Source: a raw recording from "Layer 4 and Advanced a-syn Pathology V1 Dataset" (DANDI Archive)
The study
Alpha-synuclein preformed fibrils, which seed Lewy-like aggregates, were injected into mouse primary visual cortex (V1), and neuronal calcium was imaged there in vivo: layer 4 at 3-6 months after injection, and other mice at an advanced stage of pathology. The files do not say whether this mouse got fibrils or was a control.

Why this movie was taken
It is one of many runs collected to follow V1 activity over time and across mice; nobody chose it for what it shows. A live Scnn1a-Cre:GCaMP8s mouse, 6 months after injection, in a run labelled DG (read as drifting gratings; stimulus times not stored). Two-photon imaging of GCaMP8s, mainly in layer 4 excitatory neurons; it brightens when they fire and does not label aggregates. Left: fluorescence, fixed contrast. Right: same field, dF/F against each pixel's 30th percentile in this clip, 0% black to +55% white; fine speckle is noise, embossed edges are tissue motion. 59.6 s excerpt, 150 frames, about 0.4 s apart, each averaging 4 raw frames (10 per second), so brief events are blurred. Rigidly aligned; bleaching not corrected. Scale not recorded; view may be rotated or mirrored.

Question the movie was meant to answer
Which cells, if any, change in calcium signal during this visual stimulation run, when, and are any changes shared across the field?

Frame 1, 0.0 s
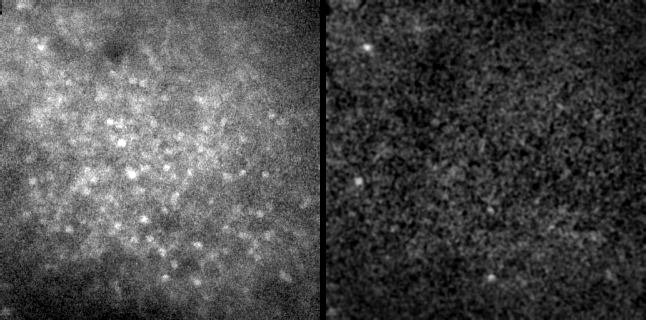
Layer 4 excitatory neurons of primary visual cortex fill this field, packed as small GCaMP8s-expressing cell bodies within a hazy glow that probably comes from their processes and out-of-focus cells. From other work, these neurons receive visual drive from the thalamus, recurrent excitation from one another and restraint from local inhibitory cells, and many fire best to a particular grating orientation or direction. Spikes open voltage-gated calcium channels, and GCaMP8s binds the incoming calcium and brightens, then dims as calcium is cleared. The run asks which cells are recruited during presumed gratings, and whether they act singly or together. Alpha-synuclein is normally concentrated at presynaptic terminals, so seeded aggregates could disturb this circuit, but this mouse's treatment is unknown and the sensor does not show aggregates.

At the start, the population is mostly near its own baseline, with sparse activity. Three widely separated cell-sized spots stand clearly above baseline in dF/F, and a fourth is weaker, consistent with individual neurons that are firing or have just fired. Many of the brightest cell bodies in raw fluorescence barely register in dF/F, so their brightness probably reflects sensor expression or resting calcium. No field-wide rise is evident, and one frame cannot tie these signals to a stimulus.

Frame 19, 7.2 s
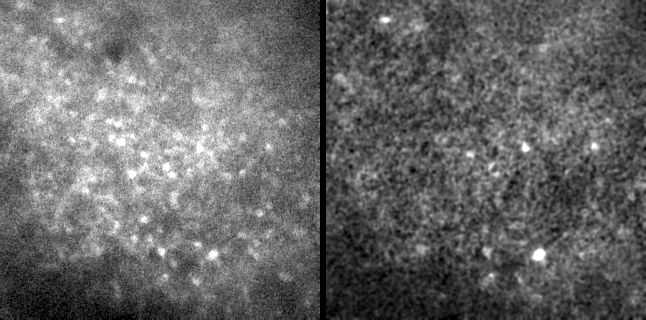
Layer 4 neurons are now recruited a few at a time, in shifting combinations rather than as one burst. The early active cells drop back toward baseline, the upper-left one last, as their calcium is cleared. By 2.4 s two neighbours low in the field are active, and they do not move together: one is strong first, then dims as the other peaks at 3.6 s, then recovers and stays bright at 6.0 and 7.2 s while its partner fades. That second rise implies renewed firing, since calcium clearance alone could only dim it. A more central cell peaks near 4.8 s, and by 7.2 s several scattered cells have joined.

Such staggered activity could reflect neurons tuned to different gratings, but spontaneous firing would also fit without stimulus times. The hazy background also rises modestly over much of the field by 7.2 s, possibly from shared activity in neuronal processes, though a small focus shift could contribute.

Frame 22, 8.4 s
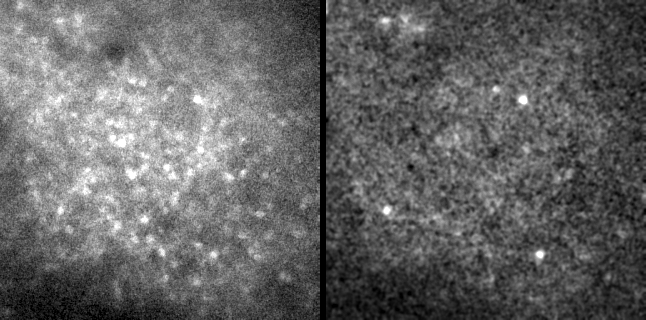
Layer 4 activity passes from one small set of neurons to another within about a second. The two cells right of centre that were active together at 7.2 s fade in parallel, dimmer at 7.6 s and near baseline by 8.4 s, as expected if firing stops and calcium is cleared. As they fade, a neuron above them jumps from baseline at 7.6 s to strong at 8.0 s and stays bright. A weaker neighbour follows, clearer at 8.4 s, when a distant cell at lower left also becomes bright. Such fast rises with slower falls fit bursts of spikes loading GCaMP8s.

The handover is not complete: the strong low cell stays active throughout, though weaker by 8.4 s, so it is probably still firing or only slowly losing calcium. A change in grating could swap the tuned subset like this, but so could ongoing spontaneous activity. The background haze stays raised over the whole field, roughly 17-20% above baseline, so the handover between single cells plays out on top of a shared elevation rather than instead of one.

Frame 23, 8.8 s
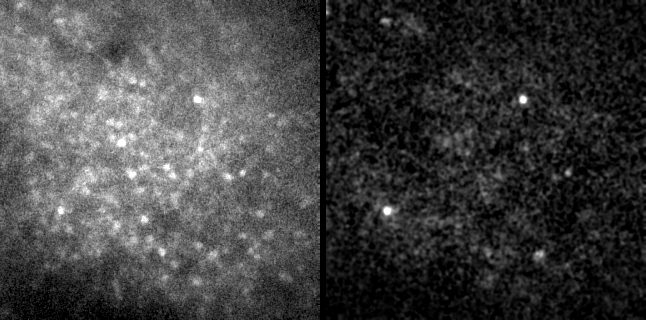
A shared signal across layer 4 drops within 0.4 s while two widely separated neurons stay strongly active. Mean fluorescence falls by about 13% of baseline, almost equally in every half of the field, and the cell bodies keep their pattern, so a focus shift is a poor explanation. More likely, common input to many neurons eased and calcium fell together in their processes and out-of-focus cells: in mouse V1 such neuropil activity is coherent over at least 200 micrometres (PMC5519560), and GCaMP8 sensors report it strongly (PMC10060165). A change in excitation light would look similar and cannot be excluded.

The upper neuron and the lower-left one resist this fall and even gain contrast against their surroundings, so both probably fired again within the last half second. The strong low cell fades, and the upper neuron's weaker neighbour returns to background; both lose more signal than the surrounding haze, so their own firing has probably slowed or stopped. A cell at the right now stands out slightly, perhaps starting to respond.

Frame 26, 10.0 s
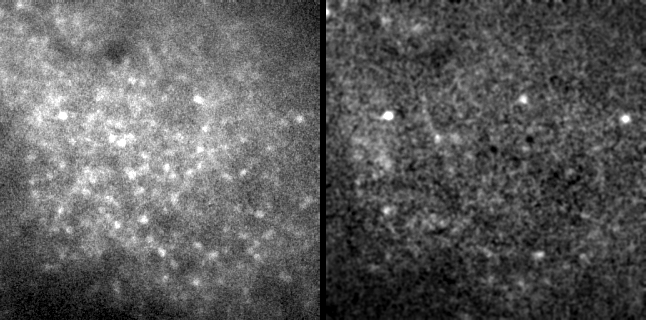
Layer 4 gains two widely separated active neurons as the shared signal rebounds. The field-wide haze falls further to a low at 9.2 s, then climbs strongly by 10.0 s. A far-right neuron begins rising at 9.6 s and is bright at 10.0 s, while one on the left jumps from baseline within that last 0.4 s. Both outstrip the haze, consistent with bursts of spikes, perhaps as common input recruits the network. A thin process also appears, leading to a weakly brightened spot, possibly a dendrite carrying calcium.

A few bright cell bodies stay at or slightly below their own baseline amid the brighter haze, so they did not share the rise; slight jitter could deepen these one-frame dips. The arrangement of the other cell bodies is unchanged and all parts of the field rise together, which fits shared activity in processes better than a focus shift, although brighter excitation could do the same. The upper and lower-left neurons decline overall, as expected when firing slows and calcium is cleared, while the low cell keeps a modest signal. The right-hand cell I suggested at 8.8 s was starting to respond instead faded by 9.6 s.

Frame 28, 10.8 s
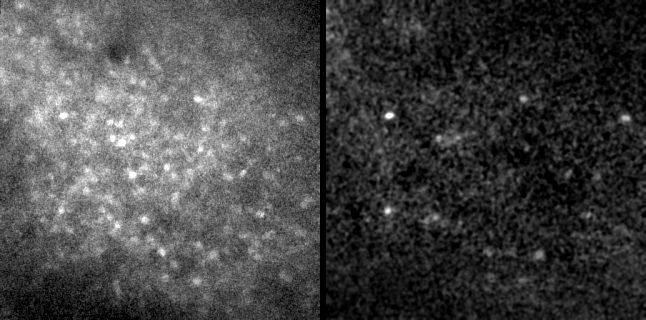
Layer 4 keeps a few neurons active as the shared signal ebbs again: the haze eases at 10.4 s and is down to about half its recent height by 10.8 s. The left neuron climbs slightly even so, reaching its peak now, so it is probably still firing rather than only holding calcium from its first spikes. The far-right neuron, recruited at nearly the same time, fades steadily, as expected if its burst was shorter. The lower-left cell holds or gains a little while the haze falls, which hints at renewed firing after its earlier decline. The upper and low cells keep only weak signals.

The thin process is gone by 10.4 s, while the spot at its end persists and a small patch beside it brightens. A brief calcium signal in a dendrite could fade this way and leave activity near a cell body, but one frame cannot establish that. The below-baseline spots change position, then largely vanish, which fits frame-to-frame jitter in a few bright cells. The cell pattern as a whole does not change, so the haze rebound may still reflect shared network drive.

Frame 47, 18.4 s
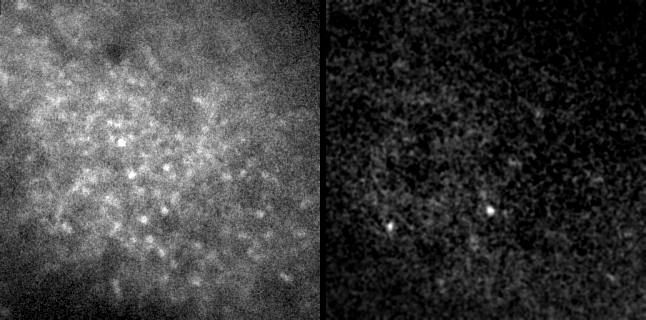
Layer 4 keeps recruiting a few neurons at a time, and two cells become active twice. The far-right neuron loses half its peak by 11.2 s, whereas the left one holds until about 11.6 s and nears baseline only around 14 s, as expected once bursts of different length end and calcium is cleared; the lower-left cell declines more slowly still. Its neighbour just below is active near 12.0 s, quiet by 13.6 s, then jumps at 16.8-17.2 s and stays bright at 18.4 s. A cell low and near the centre peaks at 12.4-12.8 s, is quiet by about 15 s and is as strong again at 18.4 s. Their returns imply new spikes, perhaps from a repeated preferred grating or spontaneous firing. A third cell, left of centre, jumps at 15.6 s, peaks near 16.0 s and is gone by 17.6 s.

The haze dips to about 5% below baseline at 13.6 s and again at 14.4 s, then jumps by 12% at 15.6 s before falling. Cell bodies stay sharp and in place through the dip and rebound, so a fall and return of shared activity fits better than focus, with excitation light the main alternative. The tissue does move at 17.2-18.0 s, when the image briefly softens, but the haze is low then. The repeated cells do not follow it consistently, which supports their own firing.

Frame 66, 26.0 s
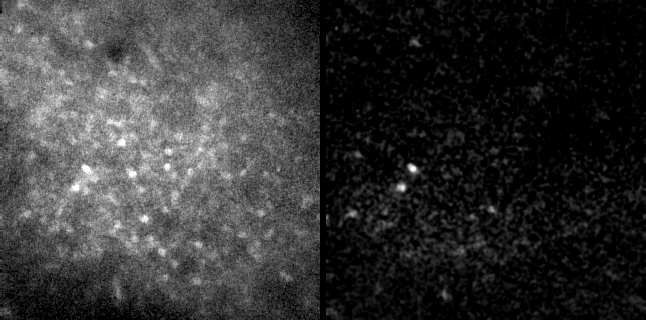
Layer 4 keeps one neuron returning to activity while others fire around it. The low central cell stays bright to 20.4 s, dips by 20.8-22.0 s, rises again at 22.4 s, is strongest near 24.4 s and has lost about 40% of that by 26.0 s. Calcium clearance alone could not produce those rises, so it probably fires repeated bursts. The lower cell of the lower-left pair also stays bright to about 20.4 s and then declines slowly; it outshines the haze around it, so it was firing too. At 21.6-22.0 s the left neuron that was active near 10.8 s fires again, together with a neuron near the bottom edge; both have roughly halved by 23.6 s. At 25.6 s two close neighbours left of centre jump from baseline together and are strong at 26.0 s, perhaps through shared input. They are not locked: the lower one is the cell that fired alone at 16.0 s.

The haze is strong at 23.6 s but drops mainly on the right at 20.8 and 24.8 s. Cell bodies keep their pattern across the largest swings, so uneven shared activity in neighbouring patches of processes is plausible. A slight shift near 24.8 s leaves tissue motion as a contributor.

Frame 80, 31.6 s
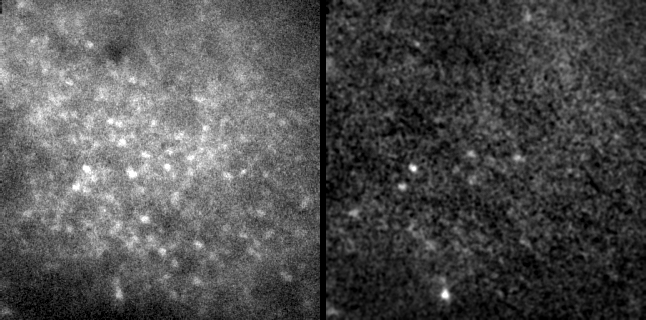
Layer 4 goes quieter and then recruits neurons again. The close pair left of centre stays strong to about 27 s and then decays together, falling to roughly half its peak contrast by 28.8-29.6 s, as expected if both stop or slow their firing and clear calcium; the collapse of the haze makes the drop look more complete than it is. The upper one brightens afresh at 30.4 s and is strong by 31.6 s, while its partner follows later and more weakly, so both have probably fired again and the two are not locked together.

The neuron near the bottom edge, active earlier at 22.0 s, never goes fully quiet; it stays weak until 30.4 s, rises by 30.8 s and is among the strongest at 31.6 s, which fits a second burst. A few central cells stand out at 30.8 s and mostly weaken by 31.6 s as another to their right brightens.

The haze jumps across the field at 30.4 s and is strongest at the upper right by 31.6 s. It rises with this recruitment while the pattern of cell bodies holds, so shared drive is a reasonable cause; the dark streak fits slight sideways movement, and brighter excitation cannot be excluded.

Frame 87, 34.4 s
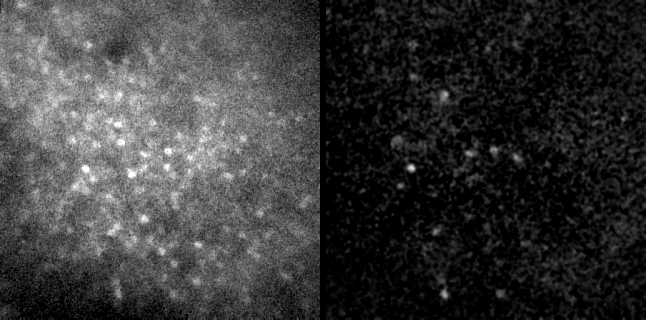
Layer 4 neurons recruited together now separate by how long they keep firing. In the close pair left of centre, the lower cell jumps to its peak at 32.0 s, then fades over about 2 s, as expected when a brief burst ends and calcium is cleared. The upper cell stays bright through 34.4 s, so it is probably still firing. This strengthens the earlier view that the pair can be recruited at similar times without being locked together. A far-left cell peaks at 32.0-32.4 s and is lost by 33.6 s, and a cell just above the pair fires briefly around 33.2-33.6 s, while the neuron near the bottom edge and the one right of centre hold until about 34.0 s, then weaken.

At 34.4 s the haze, high until then, falls by 7.5% within 0.4 s, yet an upper cell and a central one newly stand out. Both were already rising at 34.0 s, before the drop, and the pattern of cell bodies is unchanged across it, so their own firing is the likelier cause. The haze itself may have fallen because shared activity eased, though a change in excitation light would look the same.

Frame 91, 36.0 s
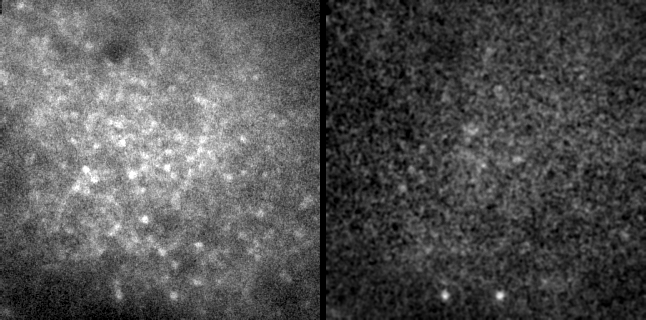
Layer 4 activity shifts to two neurons near the bottom edge as the longest-lasting cell of the close pair goes quiet. That upper pair cell, bright at 34.4 s, holds to 35.2 s, then fades and is nearly lost in the haze by 36.0 s, as expected once firing stops and calcium is cleared. Of the bottom-edge cells, the right-hand one is barely above background until 35.2 s, then jumps by 35.6 s and stays bright, a fast onset that fits a burst of spikes. Its left-hand neighbour keeps a moderate signal, looks weaker and smeared at 35.6 s, then is strong at 36.0 s, so renewed firing is likely, though motion may exaggerate the dip. They probably began separately.

The haze bottoms out at 34.8 s and climbs back by 36.0 s, slightly earlier toward the top, which a spread of shared drive or a small tilt could both produce. The upper and central cells that stood out at 34.4 s go on after the first fall in haze: the upper one is still visible at 35.6 s and the central one fades by 36.0 s. That supports short bursts of their own firing there.

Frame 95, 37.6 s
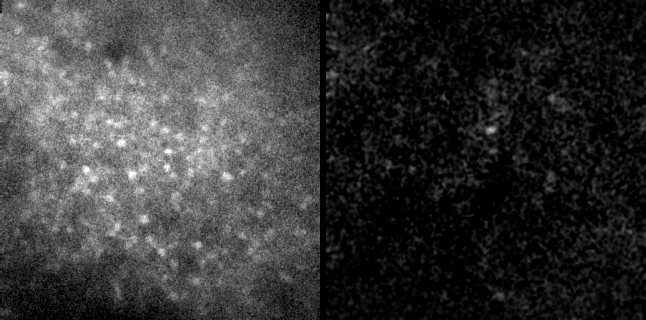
Layer 4 neurons fire in brief succession here while the population signal ebbs. Of the two bottom-edge neurons, the left loses most of its signal by 36.8 s and is nearly gone by 37.2 s, while the right fades more gradually and is only a trace at 37.6 s. Both falls fit calcium clearance after firing ends. The renewed signal I saw there at 36.0 s was therefore short-lived.

The right-of-centre neuron that was active until 34.4 s, weak at 36.0 s, peaks again at 36.4 s and is lost by 37.2-37.6 s. One just above centre, faint at 36.8 s, jumps by 37.2 s and still stands out at 37.6 s, although the haze around it collapses. That makes its firing more convincing. A far-left cell brightens at 36.8 s and then fades, but it sits at the field's edge, where motion could bring it into view.

The haze falls first in the lower field, then nearly everywhere. The cell bodies show no matching change of pattern, so a decline in shared activity remains a good explanation, and dimmer excitation or slight tilt are alternatives.

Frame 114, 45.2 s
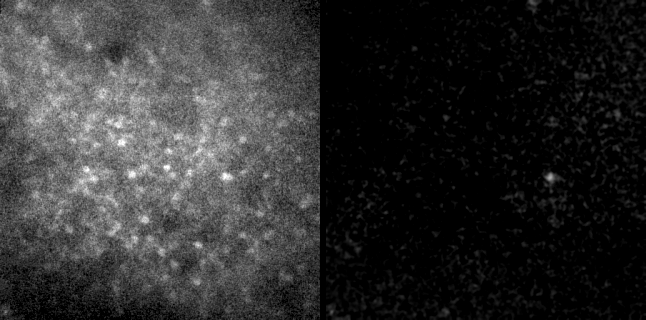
Layer 4 passes through its quietest stretch so far, then re-engages only a few neurons. The cell just above centre dims through 38.8 and 40.0 s and is lost by 41.6 s, a gradual fall that fits calcium clearance after its burst. From 40.0 to 42.8 s almost no neuron stands out. Cell bodies remain visible in raw fluorescence, so the lull probably reflects little firing, although average fluorescence is now about 5% below its level at the start, and such bleaching or drift could hide weak responses. The haze pulses up by 13% at 42.0 s and is gone 0.4 s later while recruiting almost no cells, so a shared rise need not bring strong somatic firing.

A neuron right of centre, modestly bright at 38.8 s and lost by 41.6 s, reappears faintly at 42.4-42.8 s, becomes strong at 43.2 s and persists at 45.2 s while the haze collapses around it. Renewed spiking is the likeliest cause. A distant upper-left neuron jumps at 43.6 s, 0.4 s later, is bright at 44.0 s and gone by 45.2 s, consistent with a briefer burst. The two overlap, perhaps through shared input, and the haze rises then too, but one coincidence cannot show a stimulus response.

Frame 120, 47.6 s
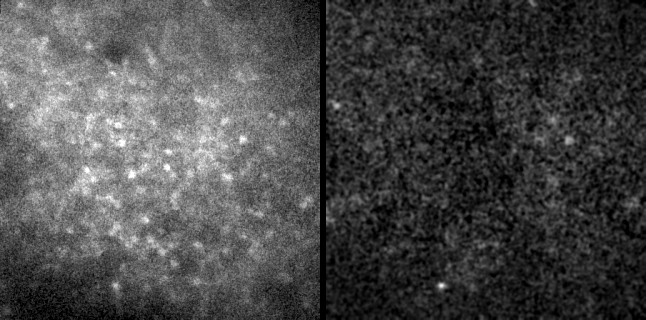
Layer 4 hands activity from one neuron to a small, scattered group. The right-of-centre neuron, strong at 45.2 s, dims by 46.0 s and loses most of its signal by 46.4-46.8 s, as expected when spiking stops and calcium is cleared. Meanwhile a far-left neuron and one above the fading cell appear at 45.6 s, and a neuron near the bottom edge follows at 46.0 s; it lies just above the one active at 36.0 s and is a different cell. The far-left cell peaks around 46.0-46.4 s, then declines to about three-quarters of that by 47.6 s, whereas the bottom-edge cell stays bright throughout, probably through continued firing. The cell above fades by 47.2 s, and another to its right stands out at 47.6 s.

The near-simultaneous onsets, as the haze rises with them, fit shared input. Yet the far-left and bottom-edge cells stay bright as the haze drops at 46.8-47.2 s, most deeply toward the centre, which supports their own firing. The cell bodies keep their pattern through this fall and return, so common activity remains plausible for the haze, with excitation changes as the alternative; the dark streak at 47.6 s suggests slight motion as well.

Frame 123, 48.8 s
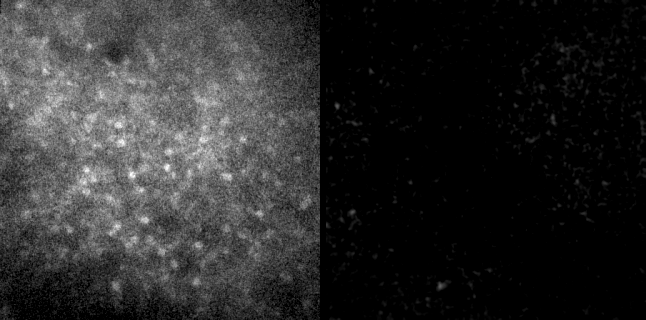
Layer 4 loses most of its active neurons over 1.2 s as the shared signal falls to one of its lowest levels. The cell that stood out at the right at 47.6 s is weak by 48.0 s and lost by 48.8 s, consistent with the end of a short burst and calcium clearance, although the falling haze exaggerates the speed. The bottom-edge neuron dims at 48.0 s, partly recovers at 48.4 s and is only modest at 48.8 s. The rebound against falling haze hints at a few more spikes, but motion could cause so small a swing. The far-left cell keeps a weak, steady signal above its surroundings.

The haze drops at or below each pixel's baseline across the centre, while faint patches linger at the upper right and the left. Cell bodies keep their shape and pattern through the fall, so reduced shared activity fits at least as well as tilt or focus change; slow bleaching has also lowered the floor, which makes the field look emptier than it is. Faint spots on the left at 48.4 s mostly vanish and are not convincing firing.

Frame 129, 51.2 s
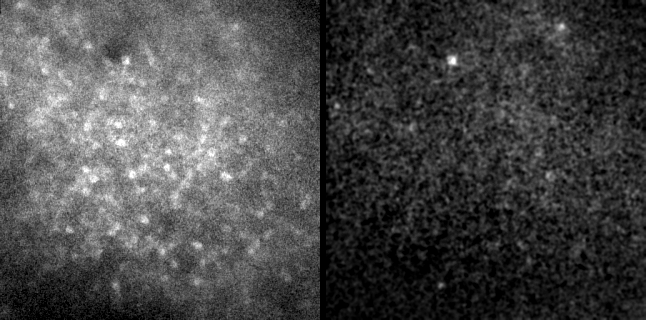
Layer 4 falls nearly silent, then one neuron switches on strongly. Through 50.4 s almost no cell stands above its baseline except the bottom-edge neuron, whose small trace persists to 51.2 s. It may still hold residual calcium or fire weakly. By 51.2 s a neuron in the upper field, beside a dark gap that is probably a blood vessel, jumps from background within 0.4 s and becomes the brightest cell in dF/F, clear in raw fluorescence too. A weaker cell appears at the upper right. Such a fast, cell-sized rise fits a burst of spikes. The haze had already returned by 50.8 s without this neuron, so the shared rise alone does not explain it.

The haze strengthens on the right at 49.2-49.6 s, sinks to about 11% below baseline everywhere by 50.4 s, then rebounds field-wide by 16% within 0.4 s. Cell bodies dim and brighten in proportion with it and keep their pattern, which points away from a focus shift. Common drive, arriving just before the two cells fire, could produce this, but a step in excitation light would scale the whole field in the same way.

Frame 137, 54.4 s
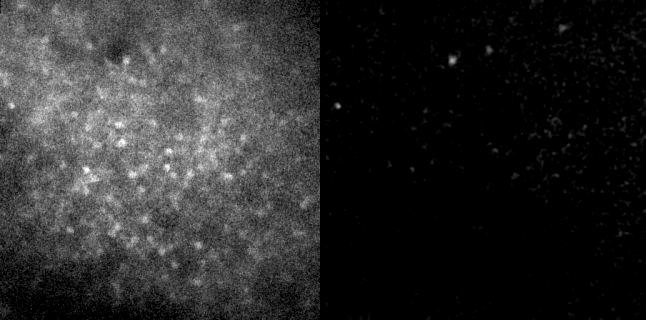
Layer 4 keeps two widely separated neurons active as the shared signal collapses, and they follow different courses. The upper neuron beside the probable vessel stays strong at 51.6 s, then fades through 53.6 s as calcium is cleared. It brightens again at 54.0 s while the haze is falling, so a second burst of spikes is likely. The far-left neuron, near background at 51.6 s, is strong by 52.4 s, peaks around 52.8-53.2 s and declines to a modest signal by 54.4 s, which fits one burst. Their offset peaks argue against a single common trigger.

At 53.6 s a cell to the right of the upper neuron emerges, the upper-right cell returns and one right of centre flashes, together with a lower-right cell already clear at 53.2 s. This small group could share input, although a slight shift of the image at the same moment may exaggerate it. The first two persist weakly; the bottom-edge neuron is down to a faint trace by 51.6 s.

The haze strengthens on the right at 52.8-53.6 s, just where most of these cells lie, then drops below baseline almost everywhere by 54.4 s, lower field first. A regional rise and fall of shared activity fits this as well as tilt does.

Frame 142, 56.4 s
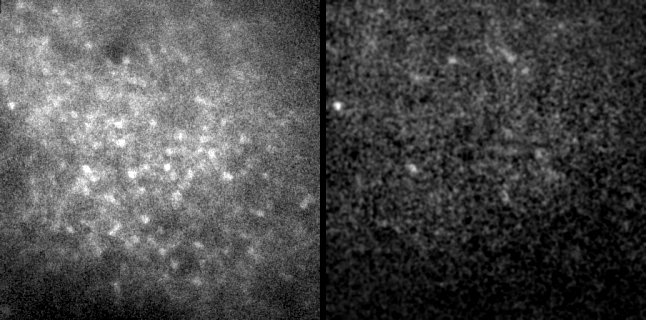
Layer 4 briefly has two upper neurons active together, then its activity shifts back to the far-left neuron. The upper neuron beside the probable vessel and the cell to its right both peak at 54.8 s, perhaps through shared input, as the haze jumps then too. The right-hand cell fades sharply by 55.2 s. The vessel-side neuron stays strong while the haze collapses, then declines to a weaker signal by 56.4 s. That supports its second burst, followed by calcium clearance, and suggests it fired longer or more strongly than its partner.

The far-left neuron flickers, is weak at 55.6-56.0 s, then becomes the brightest cell by 56.4 s. Its rise exceeds the haze, so renewed spiking is likely, though its position at the field's edge leaves motion possible. A modest cell left of centre, the upper member of the close pair active at 26-35 s, also rises above the haze, perhaps with a few spikes.

The haze sinks well below baseline by 55.6 s and returns by 56.4 s, more strongly toward the top, where a thin line, perhaps a process, also brightens. The cell bodies keep their pattern, so shared activity in processes is a fair reading, and a change in excitation light the main alternative.

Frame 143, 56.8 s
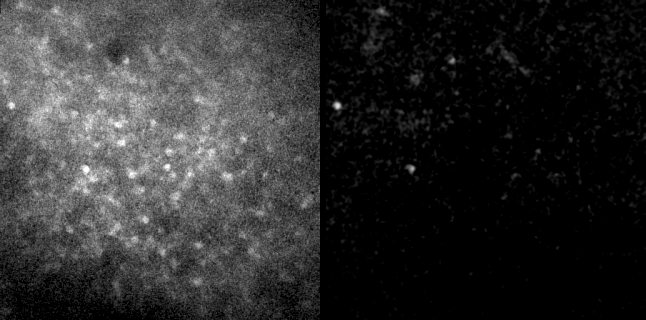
Two layer 4 neurons keep high calcium while the shared signal collapses around them within 0.4 s. The far-left neuron stays bright in both fluorescence and dF/F, which strengthens the case for renewed spiking there, because a signal made only by the shared rise should have fallen with it. The cell left of centre also holds its signal as its surroundings drop to baseline or below, so its own firing now looks likelier. Both cells could still be spiking or simply holding calcium from very recent spikes, since GCaMP8s need not dim fully in so short a time.

The vessel-side neuron keeps a modest signal that does not fall with its surroundings, so it may still be firing weakly. The haze falls by about 14%, most completely in the lower field, and lingers in faint patches and along the thin line toward the top. Many cell bodies dim in raw fluorescence too, but in proportion, and their pattern is unchanged. That does not look like a change of focus; a sudden fall in shared activity or in excitation light fits better.

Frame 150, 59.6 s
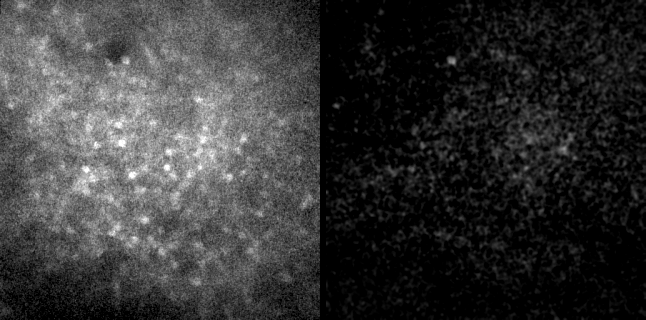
Layer 4 ends the clip nearly quiet, with only a few neurons holding calcium. The cell left of centre loses most of its signal by 57.2 s and leaves only a trace, so the firing I inferred at 56.8 s was probably already ending. The far-left neuron stays bright at 57.2 s, dims, recovers at 58.0 s by more than its surroundings do and then fades to a weak spot; a few more spikes are possible, although at the field's edge motion could mimic them. The vessel-side neuron dips by 57.2-57.6 s, then brightens at 58.0 s and holds to the end even while the haze is absent, so weak renewed firing is likely.

The haze rebounds at 58.4 s, sinks to about 12% below baseline at 59.2 s, then returns by 59.6 s, mainly right of centre, where a faint cell-sized spot is not yet convincing. The pattern of cell bodies holds through these swings, so they need not be focus shifts; shared activity and excitation light remain open. Overall, the clip best supports sparse, staggered firing on top of a fluctuating shared signal, with no demonstrable link to gratings.

